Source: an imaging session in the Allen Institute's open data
# Between flashes and between sprints: deep visual cortex in a mouse with nothing to do

This mouse had been trained to report changes in a stream of flashed pictures. On this day the reward spout was withdrawn and the pictures played regardless. The mouse, head-fixed on a running wheel, spent the time alternating between stillness and short, fast sprints, 137 of them in 75 minutes. Each sprint was a small natural experiment on its primary visual cortex.

Deep excitatory neurons began to amplify the pictures one to two seconds before the wheel moved. They stopped about a second after it halted, and total activity then fell into a lull while the pupil was still wide. Much of the firing also came when no picture was on the screen. About half of the cells that followed the flashes fired in the grey gaps between them, and the last cells in each cycle were the ones that dominated when the screen was blank.

## The circuit and the experiment

Primary visual cortex receives the eye's signals through the thalamus. Its deep excitatory neurons combine this input with local and long-range signals, and many send the result to other cortical areas or out of the cortex. Inhibitory neurons and modulators such as acetylcholine and noradrenaline set how strongly they respond.

Here 157 excitatory cells were imaged by two-photon microscopy with the calcium indicator GCaMP6f in a 118-day-old male. They lay 375 µm down, which by depth alone is near the top of layer 5. For an hour, eight familiar photographs were flashed for 250 ms each, with 500 ms of grey between flashes. One image repeated about a dozen times before another replaced it. There were 355 such changes, and 173 flashes were left out. Five minutes of blank grey screen came before and after, and the session ended with ten showings of a 30-second film.

The median sprint lasted 6.6 seconds and peaked at 51 cm/s. The mouse ran during 20% of the flashes, and image changes did not trigger the sprints.

Below, "activity" means the summed size of calcium events, a rough stand-in for firing. "Image response" means the rise in a cell's own fluorescence after a flash, with the glow of surrounding fibres removed. By that measure, 47 cells (30%) brightened reliably by at least 2% to some image, and 29 of them did so for only one. The 19 strongest began to brighten about 80 ms after the image appeared.

## 1. The cells fire in turn, through the image and the gap

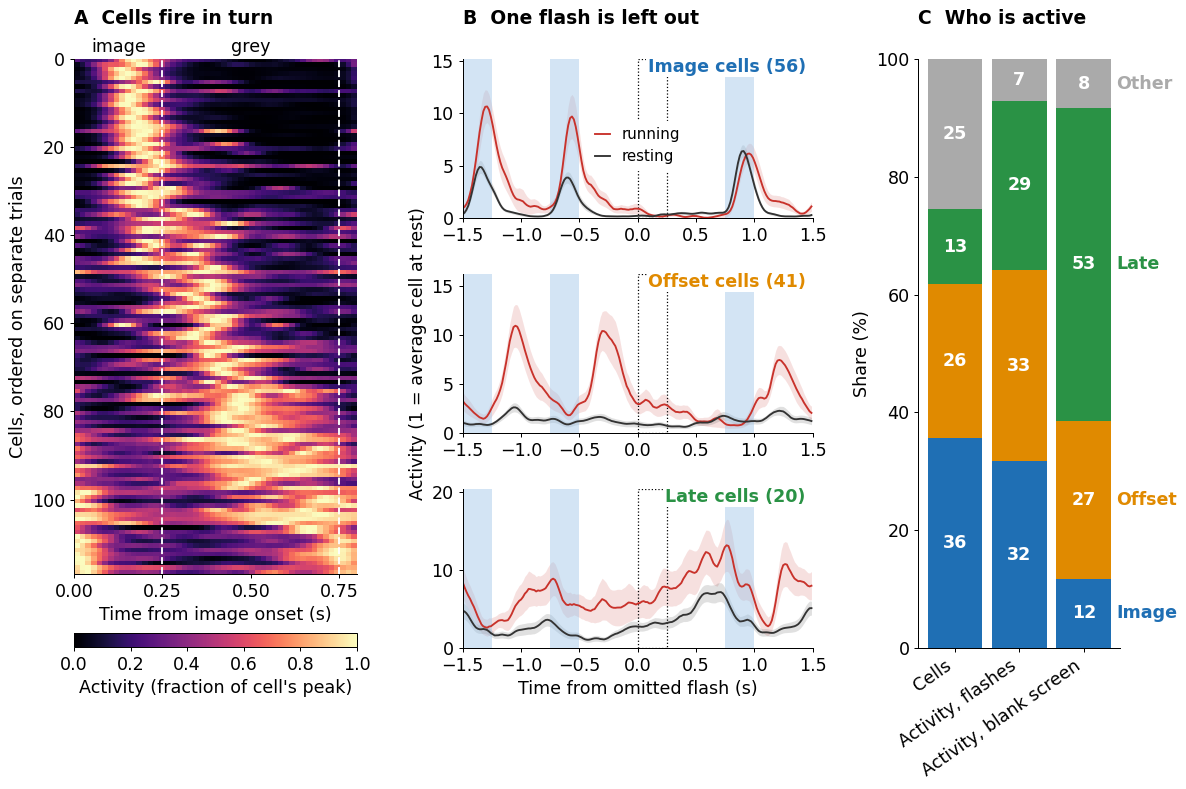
Of the 157 cells, 117 fired at a preferred moment in the 750 ms cycle, and together they covered nearly all of it (panel A). A cell's moment differed by a median of only 25 ms between separate halves of the trials. The order is a continuum, but it helps to divide it into three groups.

- **Image cells** (56) centred their activity about 0.23 s after image onset.
- **Offset cells** (41) centred theirs at 0.46 s, about 0.2 s after the picture had gone.
- **Late cells** (20) centred theirs at 0.67 s, just before the next flash.

The offset and late cells together produced 61% of all activity during the hour. This was not the fading glow of an earlier response, because their fluorescence rose during the grey.

Image cells were the most selective. On held-out trials, the best image accounted for a median 53% of an image cell's activity, 29% of an offset cell's and 20% of a late cell's, where no preference would give 12.5%. Even so, the offset and late cells retained something of the vanished picture. Their activity in the gap identified it on 37% of held-out running trials and about 22% of resting trials, against the same 12.5% chance level.

Offset cells were prominent mainly during sprints. When a running mouse was denied a flash, their activity fell to a third (panel B), so most of it depended on the preceding picture. The simplest explanation is that the return to grey is itself a stimulus, because every dark patch brightens and every bright patch dims. Rebound from inhibition could contribute, and because every flash had the same length, a much-delayed response to the picture's arrival is also possible. None of these requires the cortex to hold a memory.

## 2. The late cells dominate when there is nothing to see

The late cells behaved as though pictures interrupted them. At rest, each flash roughly halved their activity, which then climbed back through the gap. When a flash was omitted they kept climbing until the next real image cut them off, and their activity over that cycle doubled. During running the increase was 1.5-fold and uncertain, with only 30 omissions available. Of the 14 cells that individually brightened during omissions, nine were late cells.

This could pass for a signal that an expected picture is missing, but the blank screen suggests something plainer. Late cells made up 13% of the population and produced 53% of its blank-screen activity (panel C). Their share was 51% before the hour of flashes and 54% after it. Image cells, 36% of the population, produced just 12%. In the resting mouse, 1.2% of cells were active at a given moment during the flashes, within the range seen on the blank screen (0.6% before, 1.4% after). The pictures mostly changed which cells those were.

Most late cells are therefore probably spontaneously active neurons that each image inhibits, and their ramp is the recovery. At rest, 16 of the 20 were quieter during the flashes than on the blank screen, although the two most active during the flashes were exceptions. One observation leaves room for more. By the end of an omission the group reached about twice its average blank-screen level. However, that overshoot depended heavily on one cell and on which blank period served as the comparison.

In the same task, Garrett and colleagues (2020, eLife) found ramps between familiar images and through omissions in VIP cells, a class of inhibitory neuron that suppresses other inhibitory neurons. Such ramps were rare in superficial excitatory cells. This deep plane holds an excitatory minority with a similar time course. Whether VIP cells release them is a guess.

## 3. Amplification starts before the sprint and ends with it

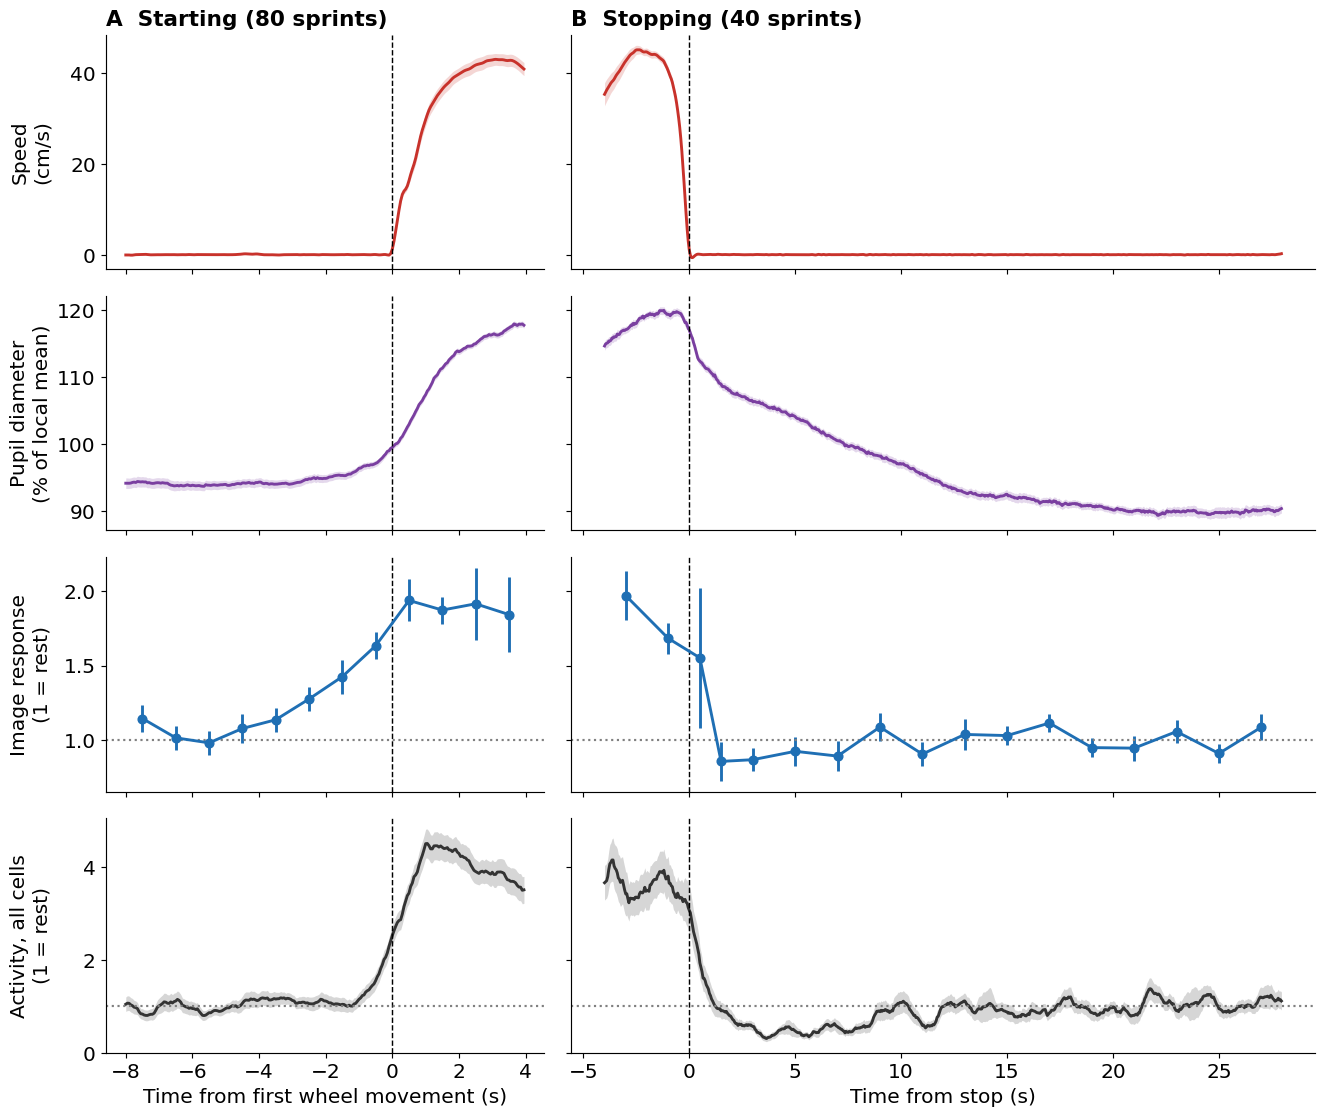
Running raised total activity during the flashes 3.6-fold. It significantly increased the activity of 123 cells and lowered that of three. Image responses grew 1.7-fold, and the population became more informative: a single flash response identified the picture on 93% of running trials, against about 80% of an equal number of resting trials. The effect resembled a switch, since image responses were as large at 5–20 cm/s as above 45 cm/s, although the slow speeds came mostly as sprints began or ended.

The change came before the movement. Across 80 sprints that followed at least ten seconds of rest, image responses were already 33% larger one to two seconds before the wheel first turned. They were 47% larger in the final second, when the pupil had widened by only 3% and total activity was just beginning to climb. The three groups then joined at different times. Image cells reached half of their rise in activity as the wheel started, offset cells 0.35 s later and late cells 1.3 s later.

Stopping was abrupt. Activity fell halfway to its resting level within about 0.4 s, whereas the pupil took 4.7 s. A wide pupil alone therefore did not mean a responsive cortex. At matched pupil size, running still gave about four times the activity and 1.5 times the image response. The resting pupil also widened by 20% over the hour while resting image responses stayed constant. Matching for eye position or for sideways movement of the brain likewise left the running effect intact.

The early rise points to a central signal that prepares the cortex along with the body, although small movements that did not turn the wheel cannot be excluded. Reimer and colleagues (2016, Nature Communications) found that both cholinergic and noradrenergic axons in cortex become active before walking. Cholinergic activity lasts through the walk and then decays slowly with the pupil, while noradrenergic activity fades during the walk and falls quickly at its end. Either could start the amplification seen here, but neither alone matches image responses that stayed large throughout a sprint and then dropped suddenly. The two may act together, or with an input tied directly to locomotion.

## 4. A lull follows the sprints, largely because three bursting cells are slow to return

After a sprint the population fell below its resting level. Between two and seven seconds after a stop, activity was 47% of what it would be 20–28 seconds after, even though the pupil was 16% wider. The dip appeared in 36 of the 40 stops that led into a long rest. Image responses stayed close to their usual resting size, so the circuit still reported the pictures.

More than half of the missing activity belonged to the three cells that running suppressed. These cells fired in sporadic, very large bursts, roughly one or two a minute each, and favoured the gaps between pictures. Together they supplied 22% of the population's resting activity during the flashes. They were almost silent just after a stop and, on average, built up over tens of seconds. Beyond 45 seconds of rest their pooled activity was about 13 times its early level.

The other 154 cells dipped less, to 65%, and had recovered after about 12 seconds. Among them, the cells that fired in the gaps dipped about as much as the image cells.

Fatigue explains the lull poorly. Sprints with more activity were not followed by deeper lulls, and the three cells had hardly fired during the sprint. A better guess is that arousal holds back their bursts and releases them as it drains away. The lull was not clear in the blank and film periods, but these held few long rests.

## 5. The cells that repetition weakens are the cells that running strengthens

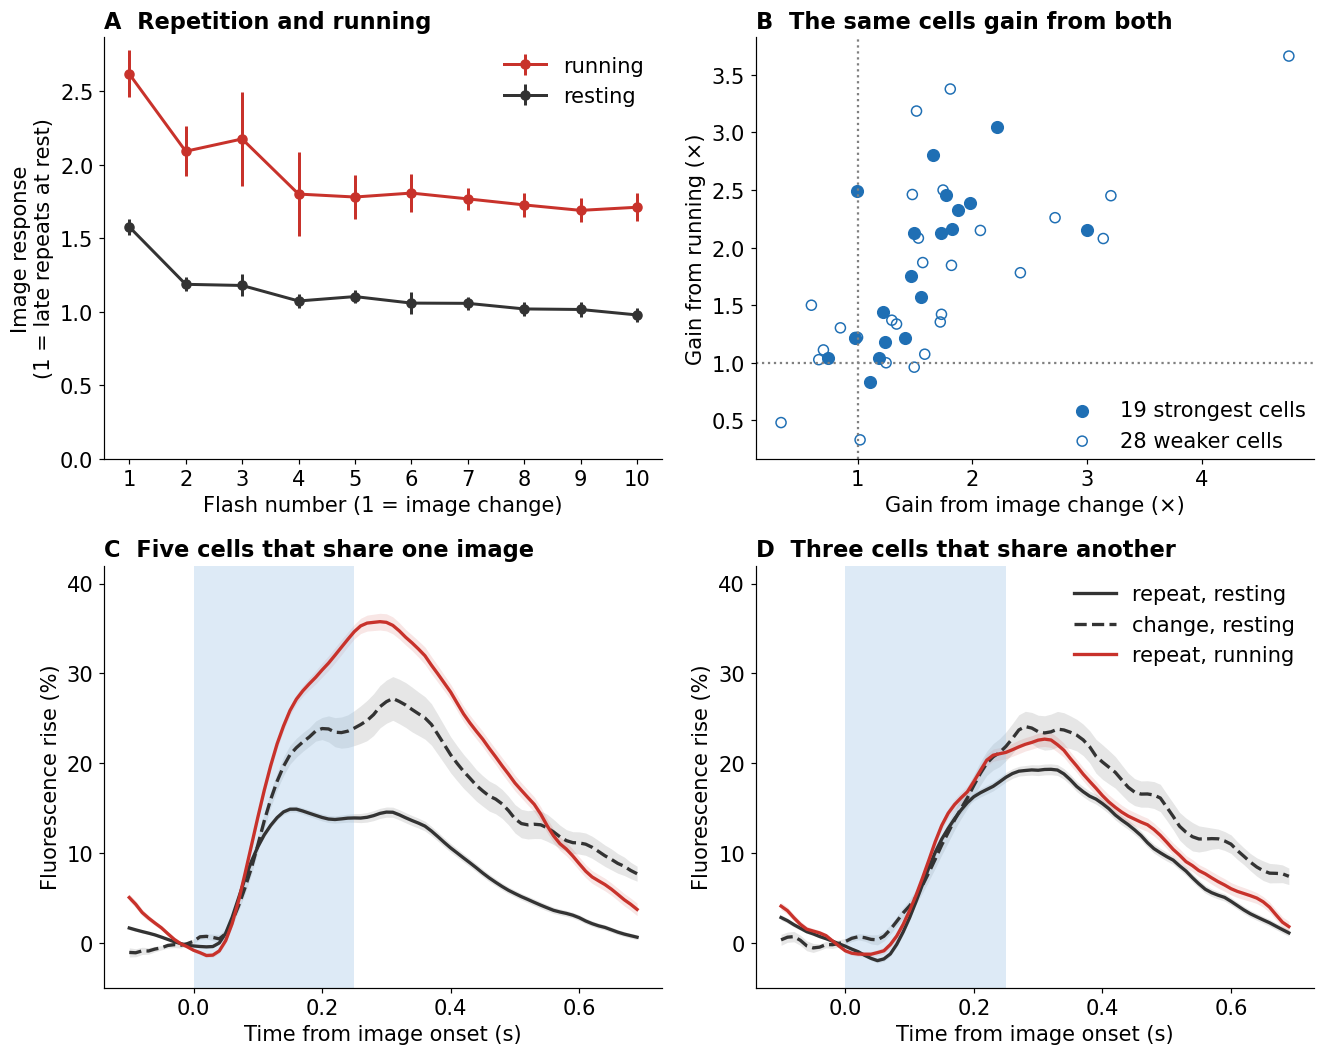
Although changes earned nothing, the cells still marked them. At rest, the first flash of a different image evoked 1.6 times the response to late repeats. Part of this arises because a repeat starts on the fading calcium of the previous flash, and allowing for that leaves 1.2 to 1.4 times. Most of the advantage was gone by the second flash (panel A).

A pause did about as well as a change. After one omitted flash, the same old image evoked 1.5 times its usual resting response, or 1.3 times with the same allowance. Much of this adaptation therefore wears off with just 750 ms of extra grey. That fits the proposal of Hu and colleagues (2021, PLoS Computational Biology) that briefly depressed synapses supply the memory needed for this task. Recovery after an omission was not evident during running, though only 21 trials tested it.

Cells differed widely, and the ones that gained most from a change also gained most from running (rank correlation 0.68 across 47 cells; panel B). The link survived allowing for response size and preferred image (0.57), although that stricter test was inconclusive among the 19 strongest cells alone.

Two small groups, chosen for their contrast, illustrate this. Five cells that shared a preferred image stopped brightening about 150 ms into a repeated flash at rest, at 15% above baseline. A change carried them to 27%, and running to 36% (panel C). Three cells that preferred another image kept brightening throughout the flash even at rest, and stayed between 19% and 24% in all three conditions (panel D). Among the strongest cells, running multiplied the early part of the response by 1.4 and the later part by 2.0.

Horrocks and colleagues (2024, Nature Communications) showed with electrodes that locomotion turns transient visual responses into sustained ones. A plausible reading here is that delayed inhibition cuts some responses short, and that both running and a fresh image help the cell overcome it. Some adaptation survived in the running mouse, where changes evoked about 1.5 times the repeat response. Allowing for leftover calcium reduced this to 1.1–1.2 times, however, and left the strongest cells with no clear advantage.

## 6. Cells that share an image fluctuate together while it drives them

Strongly responding cells with the same preferred image had their large and small responses on the same flashes. At rest, their trial-to-trial correlation averaged 0.28 over 24 pairs, against 0.01 for pairs with different preferences. Ten of the 24 pairs came from the five cells described above, which correlated about twice as strongly as the rest. The link held after allowing for pupil size, eye position and repetition, and fell only to 0.24 after allowing for the response of the surrounding fibres. One pair 300 µm apart correlated at 0.41, too distant for one cell's light to leak into the other.

On the blank screen the same pairs had an average correlation near zero. These groups showed no sign of replaying their images spontaneously, although many members were so quiet that weak replay could have been missed. Their coordination most likely comes from a shared visual input that varies between flashes, or from mutual connections that matter only once the cells are near threshold.

## 7. The film recruits quiet cells, most of all during sprints

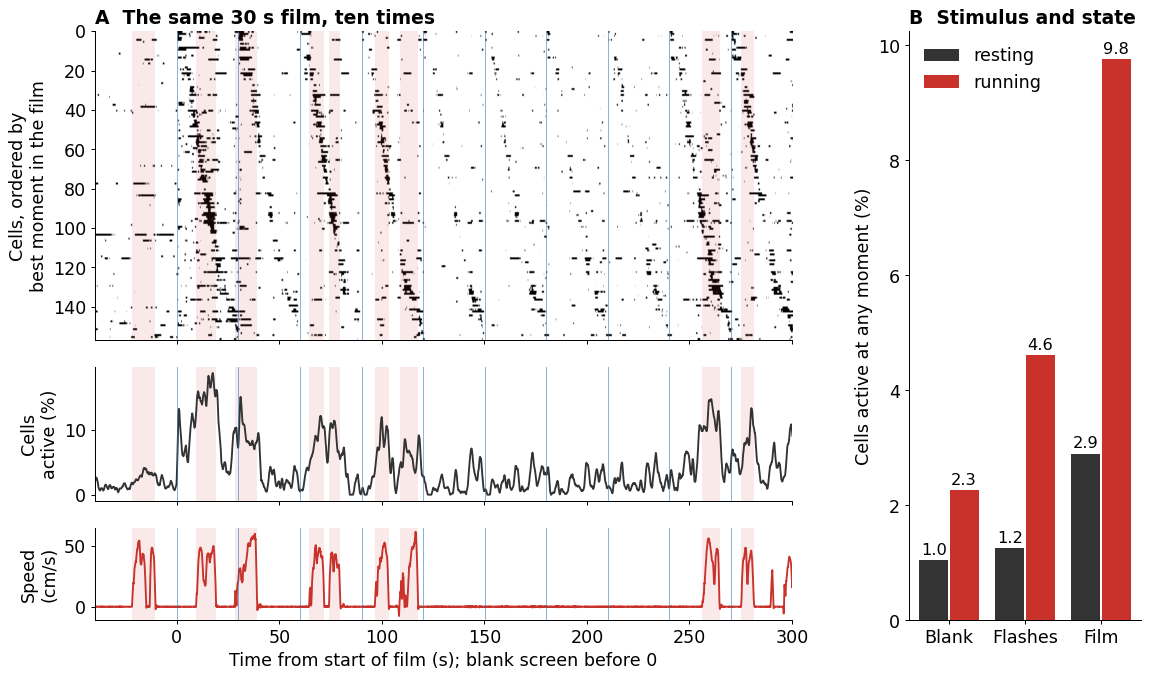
The eight photographs understated what this population could do. The film drove repeatable responses in 99 cells, 68 of which had no clear image response. The 40 mostly quiet cells that ignored the rhythm of the flashes were seven times more active during the film, with running taken into account, against two to three times for the other groups. How active a cell was during the flashes said little about how active it would be during the film (rank correlation 0.24, against 0.68 between the first and last five minutes of flashes).

The film's effect seemed at first to wear off. On average 10.6% of cells were active at any moment in the first showing, 5.1% in the next three and 2.0% in showings five to eight. But those four showings fell within a 139-second rest. When the mouse ran again in the last two, the figure returned to 6.1% (panel A). Much of what looked like habituation was a change of state, although the first showing remained the strongest.

The same moments of the film evoked 3.8 times more activity during running than at rest. The pattern across cells was also more repeatable, correlating at about 0.5 between running showings and 0.3 between resting ones, perhaps because larger responses stand clearer of the noise. Running added about one percentage point of active cells on the blank screen, three during flashes and seven during the film (panel B). This is what one would expect if running brings cells closer to threshold and the visual input decides which of them cross it. The film's advantage could come from its motion, its variety or its lesser familiarity, and this session cannot separate them.

## What this session suggests

In this patch of deep cortex, selective cells answer a picture, less selective cells fire after it has gone, and a small spontaneously active group resumes until the next picture interrupts it. Locomotion scales all three. It does so on a schedule that the pupil reports poorly, building before the first step and collapsing within about a second of the last. A few bursting cells follow the opposite rule and return only as the rest lengthens.

These results come from one plane in one mouse, and no inhibitory cell or modulator was recorded. Calcium imaging misses isolated spikes and exaggerates bursts, so the ratios are not ratios of firing rate, and cells that never fired would not have been counted. Whether the three timing groups differ in their inputs or send their axons to different targets remains open.

